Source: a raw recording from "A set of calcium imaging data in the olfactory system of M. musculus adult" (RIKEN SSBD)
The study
In vivo two-photon GCaMP imaging of the adult mouse olfactory system (sensory neurons, their axon terminals in glomeruli, and mitral/tufted cells), comparing activity during nasal airflow and during odors at several dilutions.

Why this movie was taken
It is one of a series pairing two odors (guaiacol, acetophenone) with periodic or continuous nasal airflow. This trial is guaiacol 1:1000 with periodic airflow, one artificial sniff per 0.6 s; odor, dilution and airflow are inferred from file labels (the sniff period also from the series' signals). The signal is thought to come from mitral/tufted cell dendrites in glomeruli (inferred); the GCaMP variant is not recorded. Both panels show the same 509 x 24 µm strip, 0.66 µm per pixel. Top: gray fluorescence, fixed contrast, lightly smoothed. Bottom: dF/F against the mean of 47-52 s, blurred by 4 µm: black no change, red +30%, yellow +80%, white +150% or more, blue -25%, cyan -50%. 207 frames, 0.106 s apart, each the mean of 3 scans, cover 47.0 to 68.8 s of a 76 s recording. Stimulus times are not recorded; odor onset is inferred at about 54 s. There is no motion or bleaching correction, so tissue shifts can also change the dF/F colors. Single structures are not labeled.

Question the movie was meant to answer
Does mitral/tufted cell fluorescence change around the inferred odor time under periodic airflow, and if so where along the strip, in which direction and with what timing?

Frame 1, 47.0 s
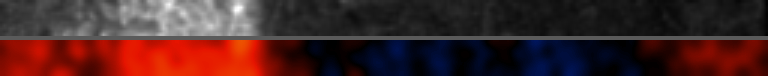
The strip crosses the glomerular layer of the olfactory bulb, where the GCaMP signal probably comes from apical dendrites of mitral and tufted cells. Each glomerulus gathers axons of sensory neurons that express one receptor type. Their glutamate depolarizes the tufts, calcium enters, and GCaMP brightens. Periglomerular and other interneurons add inhibition, so an odor can raise or lower a glomerulus's output. Sensory neurons are also known to respond to airflow pressure itself, so each artificial sniff, every 0.6 s here, may drive tufts without odor. The experiment asks how guaiacol, expected near 54 s, changes activity already paced by airflow.

At this pre-odor moment, one densely labeled neuropil stretch, roughly 100 µm wide and sharply bounded, is active: its fluorescence is about 30-50% above its own 47-52 s mean. Its size and edge suit a single glomerulus, though that is my inference. The dimmer neuropil beside it is raised more weakly and patchily, while most of the long, dim remainder sits at or slightly below its mean, with a faint rise at the far end. Probably we have caught this glomerulus near the peak of an airflow-driven calcium transient, but one frame cannot separate that from spontaneous activity or tissue movement.

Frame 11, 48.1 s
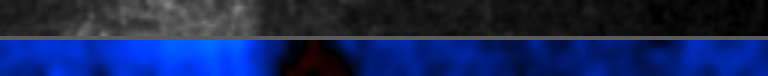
The presumed glomerulus is cycling, and its pace fits the airflow. From its peak at 47.0 s its fluorescence falls to about 35% below its mean within 0.4 s, rises again to roughly 30% above at 47.6 s, then drops to nearly 30% below by 48.0 s. A repeat time of some 0.6 s matches one artificial sniff, which strengthens the earlier reading of an airflow-driven transient. Probably each puff depolarizes the tufts and much of the calcium is cleared before the next, though two peaks cannot prove locking.

The dim neuropil beyond the glomerulus's edge swings only about 10% and seems to lag it by roughly 0.1 s: it is low at 47.0 and 47.5 s and rises a frame or two later. Differences in sniff phase, known between mitral and tufted cells [PMC7378796], could explain this. Now most of the strip is low together, but the fine dendritic texture keeps its place and pattern from peak to trough, so the fall needs no focus shift; GCaMP6f, for one, resolves sniff-locked signals in these cells [PMC7378796]. Odor is not yet expected.

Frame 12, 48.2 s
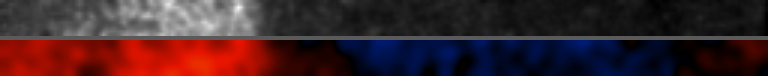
The presumed glomerulus fires its third surge, and the timing strengthens the case for airflow pacing. Its fluorescence swings from about 25-30% below its mean to nearly 30% above within one 0.1 s frame, 1.2 s after the 47.0 s peak, which is two sniff periods. Probably a puff drives sensory axons to release glutamate nearly synchronously, so many tuft dendrites load with calcium together. The dimmer neuropil on the glomerulus's other flank surges with it, from nearly 20% below its mean to 20% above, so the puff drives more than the brightest tissue.

Beyond the sharp edge, the middle of the strip stays slightly below its mean while the glomerulus is high, as in the two earlier peaks; only the far end recovers to just above it. That fits a later sniff phase there, or weak inhibition. The edge and the dendritic texture inside it hold still as the tissue brightens, so this near doubling is better explained by calcium than by sideways or focus movement.

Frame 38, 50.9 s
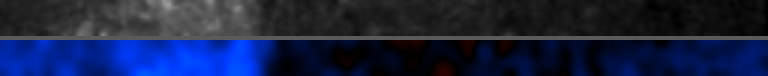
The presumed glomerulus keeps cycling at the sniff pace, with no sign of a lasting change. It stands nearly 30% above its mean again at 50.0 s, three sniff periods after the 48.2 s peak and five after 47.0 s. It falls roughly 25-35% below its mean at 48.6, 49.1 and 50.9 s, moments that fall 0.3-0.4 s into the cycle. This repeatability makes airflow-paced drive likelier than spontaneous activity: puffs probably excite sensory axons, and tuft calcium largely clears between them.

The dim neuropil beyond the edge shares the rhythm later in the cycle. It is slightly low at 50.0 s, with the glomerulus at its peak, but about 12-15% up at 49.5 s, roughly 0.1 s past a predicted peak. A later sniff phase fits better than steady inhibition. Breathing is an unlikely source, because in a trial of the same field with continuous airflow the 0.6 s rhythm is absent before odor; puffs could still nudge the tissue, but its texture stays in register. No odor effect is expected yet; this is the baseline for guaiacol.

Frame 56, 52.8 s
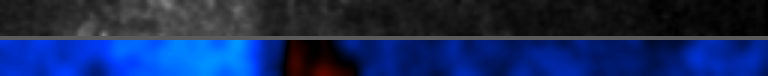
The presumed glomerulus goes through three more airflow-paced cycles, still with no sign of an odor response. It peaks about 27-30% above its mean at 51.2, 51.8 and 52.4 s, and sinks about 30-35% below it at 51.6, 52.2 and 52.8 s. These times fit the 0.6 s rhythm predicted from 47.0 s, so puff-driven excitation of the tufts remains the best reading. The peaks keep their height, so there is no sign of adaptation to the puffs.

The dim neuropil is not one uniformly delayed population: its far end follows the glomerulus by only about 0.05 s, half the lag of the stretches between. A patch roughly 45 µm wide just beyond the edge barely joins in, swinging only about 3%, and is slightly low at 52.5 s and slightly high at 52.8 s, when nearly everything else is low. It may belong to a neighboring glomerulus with a different sniff phase, but a change this small could also be noise or light from its neighbor.

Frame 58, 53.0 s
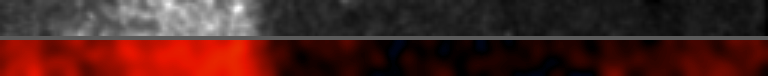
The presumed glomerulus answers another puff, reaching its peak on schedule. From the 52.8 s trough its fluorescence climbs to about 20% above its mean within 0.1 s and to roughly 30% above by 53.0 s, ten 0.6 s periods after the 47.0 s peak. Holding phase this long further favors pacing by airflow over spontaneous activity. Sensory axons probably release glutamate in a brief volley, and calcium keeps building in the tufts as it continues. The peak is close to earlier ones, so nothing here suggests odor.

The middle of the dim neuropil is still slightly low at 52.9 s, and reaches or slightly exceeds its mean at 53.0 s, consistent with a lag of roughly one frame. The patch just beyond the edge stays only weakly raised throughout, so its swing is small and perhaps early rather than late. A bright spot inside the glomerulus stays in place, and the texture around it is unchanged, which argues against movement.

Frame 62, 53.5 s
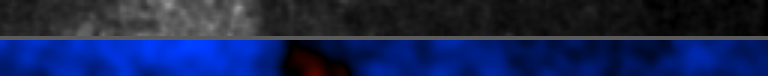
The presumed glomerulus completes another cycle without an odor response: its fluorescence falls to about 30% below its mean by 53.3 s, then begins recovering at 53.5 s, ahead of the puff expected near 53.6 s. Tuft calcium is probably being extruded and buffered between volleys; nearly half the signal is lost in 0.3 s, while the dendritic texture stays the same, so clearance rather than focus drift is the likelier cause.

The new evidence is that the dim neuropil splits into compartments with different timing. A sharply bounded stretch about 90 µm wide, toward the far end, stays roughly 10-15% up at 53.2 s while the glomerulus is already low, and falls below its mean only by 53.5 s. Its width suits a second glomerulus with a later sniff phase. The middle lags by nearly as much, about 0.1 s on average over the baseline, but its rise in this cycle is weaker. The small patch beyond the edge is instead early, slightly low at 53.3 s and back at its mean by 53.5 s, though its swing is only a few percent. Such distinct timings are hard to explain by uniform tissue movement alone.

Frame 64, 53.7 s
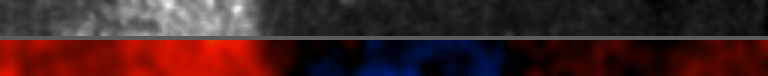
The presumed glomerulus answers the puff expected at 53.6 s, so airflow still sets its output just before the inferred odor time. Its fluorescence rises from roughly 20% below its mean to about 30% above within 0.1 s, then dips slightly by 53.7 s. Tuft calcium entry is probably brief and already giving way to clearance. The peak matches earlier ones, so there is no guaiacol response yet.

The dim neuropil again recovers in steps. The far end rises almost with the glomerulus, whereas the stretch I took for a second, later glomerulus only nears its mean at 53.6 s and passes slightly above it at 53.7 s, which supports its lag. Between that stretch and the small patch at the edge, about 100 µm of neuropil is still 10% low at 53.6 s and about 4% low at 53.7 s. It too is late, and weak or inhibited in this cycle. The small patch is slightly raised at 53.6 s and back at its mean by 53.7 s, a change too weak to fix its phase.

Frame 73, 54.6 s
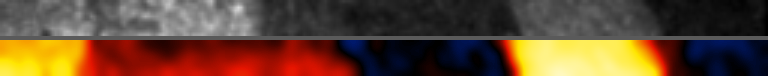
The inferred guaiacol response begins, and it selects particular compartments. The sharply bounded stretch toward the far end, which I took for a second glomerulus, stays within airflow-range swings through 54.4 s, then jumps to more than twice its mean by 54.6 s. Its confined area, about 100 µm wide, strengthens the glomerulus reading. Probably guaiacol binds the receptor its sensory axons share, and their glutamate drives a strong calcium influx into the tufts. A compartment at the opposite end of the strip, cut off by the field edge, rises by about 70-80%.

The first glomerulus peaks with the puff at 54.2 s and is slightly low at 54.4 s, yet is about 25% up at 54.6 s, when its rhythm predicts a trough. Its size is ordinary but its timing is not. The patch beyond its edge now rises similarly. The middle and far end stay slightly low, as in baseline, so this shows selectivity, not inhibition, and argues against whole-field movement.

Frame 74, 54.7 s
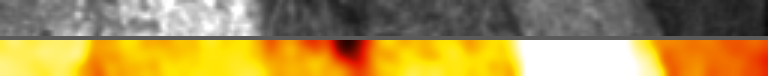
Guaiacol's apparent effect now spreads along nearly the whole strip, so the selectivity I read at 54.6 s was largely a difference in timing and strength. The second glomerulus and the compartment at the field edge lead: the former now exceeds 150% above its mean, the latter reaches roughly 100%. About 0.1 s behind them, the first glomerulus climbs from about 25% to 70-80%, more than double its baseline peaks. The middle neuropil jumps from near its mean to a similar level, and the far end to about 50%.

The rise coincides with the upstroke before the puff peak expected near 54.8 s, so probably this sniff delivers odor to many sensory axon types, while the best-tuned glomeruli crossed threshold earlier. Lateral excitation or out-of-focus light from bright neighbors could add to the dim neuropil's gain. A dark gap about 20 µm wide, perhaps a vessel or sparsely labeled space, barely changes, and the glomerular edges hold still. That argues against a uniform brightness artifact or sideways shift, but not a focus change.

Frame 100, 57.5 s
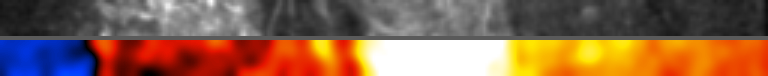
Guaiacol's presumed response now separates by compartment into sustained, sniff-paced and transient forms. The middle neuropil climbs to about 150% above its mean by 55.0 s, sags to about 90% at 55.3 s, then holds near or above 150% through 57.5 s, even when its neighbors dip. This outlasting weakens my earlier idea of light or excitation borrowed from neighbors; it is probably a separate glomerulus whose calcium is not cleared between puffs, though the saturated scale hides smaller swings.

Both presumed glomeruli keep oscillating. The second swings fully each sniff, from peaks at or above 150% to troughs near 80% at 55.8 s, 70% at 56.3 s and 60% at 57.0 s; the first swings between about 80% and 10-15%. The second now peaks just before the first, whereas before odor it peaked about 0.1 s after it. Strong drive probably advances its phase, as reported for mitral cells [PMC7378796].

The field-edge compartment instead falls from about 90% at 55.1 s to near its mean by 56.1 s, with only faint puff-timed ripples, and is nearly 20% below by 57.5 s. Interneuron inhibition or fading sensory input could explain this; its fixed border argues against sideways movement.

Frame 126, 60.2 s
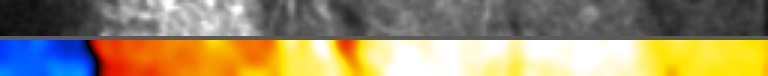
Guaiacol's presumed response persists, and airflow still paces it in most compartments. The first glomerulus peaks near 60-70% above its mean with each puff but sinks to about its mean between them, at 58.8, 59.4 and 59.9 s. Peaks and troughs both sit about 35% above their pre-odor values, so odor adds a standing level beneath an unchanged swing. Both have slipped since the first odor sniffs, probably through adaptation or growing inhibition.

Phase differences are plain: at 58.9 s, just before a puff, the second glomerulus is already near 130-150% while the far end is low, at about 30%. That supports the second's phase advance. The far end keeps about the same short lag behind the first glomerulus as before odor, 0.05-0.07 s, so the shift belongs to the second. Different receptor affinities or local inhibition could set this order.

The middle compartment keeps its plateau, slipping just below 150% by 60.2 s, perhaps early adaptation. The field-edge compartment sinks to about 30% below its mean with almost no puff-timed swing, which suits sustained interneuron inhibition or lost sensory drive; halted airflow cannot explain it, because its neighbors still follow the puffs.

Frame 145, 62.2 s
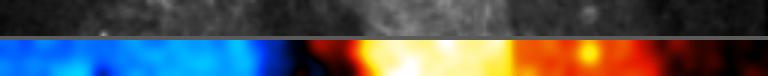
The guaiacol response now collapses in some compartments and persists in others. The first glomerulus falls from its 60.2 s puff peak to about 10-15% below its mean at 60.5 s, and stays 20-30% low through 60.7-60.9 s, across its predicted peak. It returns briefly to just below its mean at 61.2 s, about 0.1-0.2 s early, makes a smaller bump near 61.8 s, and reaches about 40% below at 62.2 s. The patch beyond its edge and the far end lose their puff-timed swings and most of their gain by 60.9 s.

Odor offset could explain the shared end of these swings after about ten odor sniffs, with interneuron inhibition or sensory depression pushing the first glomerulus below its mean. Halted airflow is less likely, because the second glomerulus still swings between about 45% and 115-135%. The middle compartment, about 100 µm wide, stays high but now cycles between about 100% and 140%, so its tufts remain strongly driven or clear calcium slowly. Fixed borders and opposite outcomes argue against whole-field movement.

A round, roughly 10 µm body in the second glomerulus stays near 80% when its surroundings dip, probably a juxtaglomerular soma clearing calcium more slowly than dendrites.

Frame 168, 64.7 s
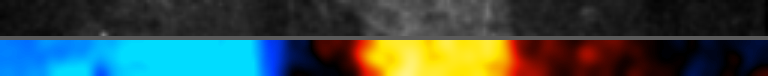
The first presumed glomerulus is now held in suppression: its fluorescence falls from about 40% below its mean at 62.2 s to about 50% below or lower by 63.1 s and stays there. It shows no upstroke at 63.8 s, when a puff peak is predicted, and its unclipped fluorescence varies by only a few percent, so its tufts have lost nearly all of the airflow response as well as the odor gain. Interneuron inhibition or depressed sensory input could cause this. Halted airflow is unlikely, because the second glomerulus still swings from about 110% at 63.1 s to 35% at 63.5 s, then back to 80% within one frame.

The second glomerulus's drive is fading: its peaks fall from about 110% at 63.1 s to 90% at 63.7 s and 75% near 64.3 s, and its troughs from some 45% to 10-15% at 64.7 s. The middle compartment declines more slowly, from roughly 120% toward 70-100%, cycling by about 30% and leading the second by some 0.1 s, so the two often move oppositely. Guaiacol may be leaving, or the axons adapting, with the middle tufts recovering last. Neighbors inside fixed borders keep diverging, which argues against whole-field drift.

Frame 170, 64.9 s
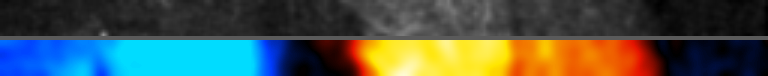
The second glomerulus is still driven by airflow: from its 64.7 s trough of about 10-15% above its mean, its fluorescence climbs to roughly 30%, then 50%, by 64.9 s, just ahead of the puff peak predicted near 65.0 s. This peak is lower than the last, near 75% at 64.3 s, so peaks and troughs are sinking together. Probably each puff still releases glutamate onto these tufts, while both the odor-boosted volley and the calcium baseline beneath it decline.

The middle compartment rises too, by only about 10%, and levels off as the second is still climbing, because it runs slightly ahead in the cycle. The first glomerulus stays at its floor of about 50% below its mean, with no visible upstroke, while the field-edge compartment recovers slightly. The far end remains just below its mean beyond a sharp border. This selective rise fits local inhibition or lost sensory input in the first glomerulus better than stopped airflow or a uniform focus change.

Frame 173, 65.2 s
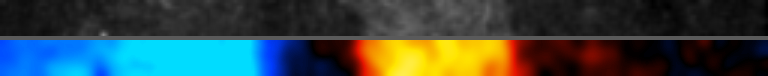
The second glomerulus finishes this airflow cycle and returns almost to its pre-odor level. From about 45-50% above its mean at 64.9 s, its fluorescence falls to roughly 35%, then 20%, then 5-10% by 65.2 s. The peak came slightly before the predicted puff peak near 65.0 s, so it still seems phase-advanced relative to baseline, when it was high late in the cycle. Its tufts probably still receive a puff-timed glutamate volley, but with little odor-raised calcium left beneath it. A small spot inside stays near 20%, possibly the slower-clearing soma noted earlier.

The middle compartment falls too, from about 90% to 70%, and levels off by 65.1 s. It therefore probably shares some puff rhythm on a slowly draining plateau. The far end instead edges up to its mean, and the first glomerulus stays near the scale's floor. These opposite changes across fixed borders argue against whole-field drift, though a local focus change could speed the second glomerulus's fall.

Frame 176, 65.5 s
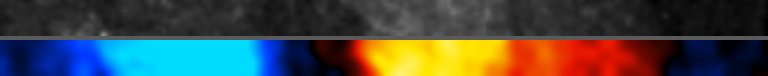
The second glomerulus answers another puff, now from a nearly drained baseline. Its fluorescence bottoms at its mean at 65.3 s, one sniff period after the 64.7 s trough and still a little above its pre-odor troughs, then climbs to nearly 30% within one frame and about 33% by 65.5 s, ahead of the puff peak predicted near 65.6 s. Odor-raised tuft calcium probably almost clears between volleys, while each volley still exceeds its pre-odor size and keeps its advanced phase.

The middle compartment turns earlier, rising from about 75% to 93% while the second is still falling, reaching 95% at 65.4 s and easing by 65.5 s. It shares the rhythm but leads by about a frame, which explains its sometimes opposite swings.

The field-edge compartment jumps from more than 35% below its mean to about 13% below at 65.5 s, probably renewed puff drive as inhibition lifts or sensory input recovers. The first glomerulus stays at the scale's floor, so recovery remains compartment-specific.

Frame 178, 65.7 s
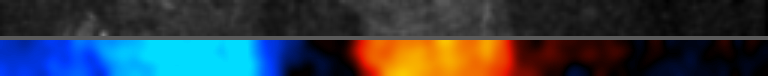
The second glomerulus ends another airflow cycle, its tufts again losing nearly all of the puff's calcium signal. Its fluorescence falls from about 33% above its mean at 65.5 s to 16% at 65.6 s and 5% by 65.7 s. Peaks near 64.9 and 65.5 s lie one sniff apart, so airflow still drives it, slightly ahead of the predicted phase.

The middle compartment drops from about 80% at 65.5 s to about 60% at 65.6-65.7 s, already below its previous low of 70-75%. Its plateau is therefore still draining beneath the rhythm, as fading odor drive would predict. The far end briefly nears its mean at 65.6 s, then dips.

The field-edge compartment holds about 12% below its mean at 65.6 s, then slips back to more than 20% below, so its 65.5 s jump is a brief, puff-timed rise rather than lasting release from inhibition. A process on its border with the first glomerulus brightens with that rise and fades with it, probably a dendrite carrying the same calcium signal. The first glomerulus remains near the scale's floor.

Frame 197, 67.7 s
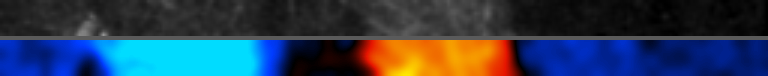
Airflow-timed output returns puff by puff where it had been suppressed, while the last odor drive drains elsewhere. The field-edge compartment peaks about 15-20% above its mean at 66.2 s, 40% at 66.8 s and 55% at 67.4 s, on predicted puffs, and sinks about 35%, 30% and 20% below between them; it is on its way down again by 67.7 s. Its puff response is growing, probably as inhibition lifts or sensory input recovers. The first glomerulus follows with smaller upstrokes, barely visible at 66.2 s, to about 40% below its mean at 66.8 s and 35% below at 67.4 s, sinking back to its floor after each.

The second glomerulus now swings only between about 15% above and 15% below its mean. The middle compartment still reaches about 85% at 66.0-66.1 and 66.6 s but only 60% near 67.2 s, falling to about 30-40% by 67.4-67.6 s, and its early phase makes it drop as the edge compartment surges. That opposition, and border processes that brighten in proportion without moving, favor local activity over a focus change.

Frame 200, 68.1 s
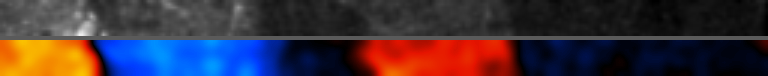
The field-edge compartment answers the puff expected near 68.0 s with its largest late response so far: from about 17% below its mean at 67.7 s it reaches its mean at 67.8 s, jumps to about 70% above by 68.0 s and has begun to ease by 68.1 s. This exceeds its 67.4 s peak and its swings of about 20% before odor, so it suggests rebound rather than simple recovery, perhaps through lifted inhibition or stronger axonal release. The first glomerulus follows in step, from about 50% below its mean to 30% below. Its airflow drive is returning, but on a still-suppressed baseline.

The middle compartment peaks earlier, near 57% at 67.7-67.8 s, then drains to about 30%, while the second glomerulus edges up to just below its mean. These opposite changes favor local activity. Processes at the edge of the field-edge compartment brighten in proportion to it, puff after puff and without moving, so they probably carry the same calcium signal rather than reveal a focus shift.

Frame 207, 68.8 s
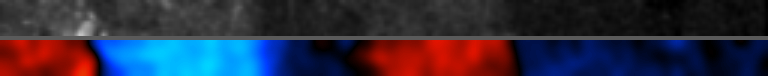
Airflow drives another well-timed cycle, while odor aftereffects still separate the compartments as the movie ends. The field-edge compartment falls from its 68.0 s peak to nearly 20% below its mean at 68.4 s, then reaches about 80% above by 68.6 s, on the predicted puff, and drops to 20% by 68.8 s. Its peaks have grown with every puff since 66.2 s, well past its pre-odor swing, which supports a rebound, probably from lifted inhibition or recovered axonal release. The first glomerulus follows in step, from the scale's floor to nearly 25% below its mean: its rhythm is returning before its level.

The middle compartment again moves oppositely, peaking near 40% at 68.3-68.4 s, below its previous peak, then easing to about 20%; its odor-raised calcium has not fully drained. The second glomerulus swings weakly at or below its mean, peaking with the first or slightly before it. Before odor it peaked about 0.1 s after the first, so its phase advance outlasts its odor-raised level. Fixed landmarks, opposite swings and unchanged registration favor local activity over a focus shift.

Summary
Sensory axons sharing one receptor converge on each glomerulus and excite mitral/tufted dendrites, and local interneurons restrain that output. Artificial sniffs pace it even without odor: from 47 to 54 s the brightest presumed glomerulus cycled every 0.6 s, between about 30% above and 35% below its mean, while the dim neuropil swung less and up to 0.1 s later. In a trial of the same field with continuous airflow this rhythm was absent before odor.

At 54.6 s a second presumed glomerulus more than doubled its fluorescence and the field-edge compartment rose strongly. By 54.7 s nearly the whole strip was up. Responses then diverged. The middle compartment held a plateau near or above 150% from 55.7 s, both glomeruli oscillated on raised baselines, and the field-edge compartment returned near its mean by 56.1 s and then fell below it. Most puff-timed odor responses ended after 60.2 s. The first glomerulus then sank to about 50% below its mean by 63.1 s, while the second and middle compartments drained over several seconds. From 66.2 s the field-edge compartment gave growing puff-timed peaks, and by 68.8 s the first glomerulus was cycling again from a low level, with the middle still 20-40% up.

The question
Yes, fluorescence changes near the inferred odor time, and the direction and timing depend on the compartment. The frames at 47.0 and 53.0 s show baseline sniff peaks. The increase appears at 54.6 s in two compartments and spreads by 54.7 s. At 57.5 s the middle is strongly raised while the field-edge compartment is low; at 65.2 s the first glomerulus is deeply suppressed while the middle remains raised; at 68.8 s recovery is uneven.

The movie answers where, which direction and when clearly. A second guaiacol trial of the same field repeats every compartment's time course almost exactly, and acetophenone gives another pattern: the field-edge compartment then keeps cycling through the odor and the first glomerulus dips from the start. So the pattern is odor-specific, although stimulus times are unrecorded and no blank trial was examined. The dendritic texture stays registered to within about 1 µm, and this repeatability makes focus change an unlikely cause.

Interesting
First, suppression arrives at different times: by 57.5 s in the field-edge compartment, but only after 60.5 s in the first glomerulus, following excitation. Both also fall below baseline under continuous airflow, so this is more than loss of the puff rhythm. It could mean separate inhibitory circuits, or depressed sensory input. I am confident of the divergence, but not of its cause. Imaging axon terminals and tufts together, with and without GABA receptor blockers, would test it.

Second, the second glomerulus peaked about 0.1 s after the first before odor, but slightly before it during odor, and it was still not late at the end, when its level was back at baseline. Phase advance under odor is known for mitral cells [PMC7378796]; its outlasting the odor may reflect lingering input or altered inhibition. My confidence is moderate to good, because averaging many cycles and the second trial agree, though 0.1 s sampling is coarse. Faster imaging with recorded airflow, across dilutions, would test it.

Third, the field-edge compartment's late puff responses, growing to about 80% above its mean, exceed its baseline swing of about 20%. They recur in the second guaiacol trial but not with continuous airflow, so they need puffs. I am fairly confident the overshoot is real; whether it is rebound after inhibition or recovered, stronger sensory input is open. Longer recordings, with axon terminals imaged as well, would separate these.

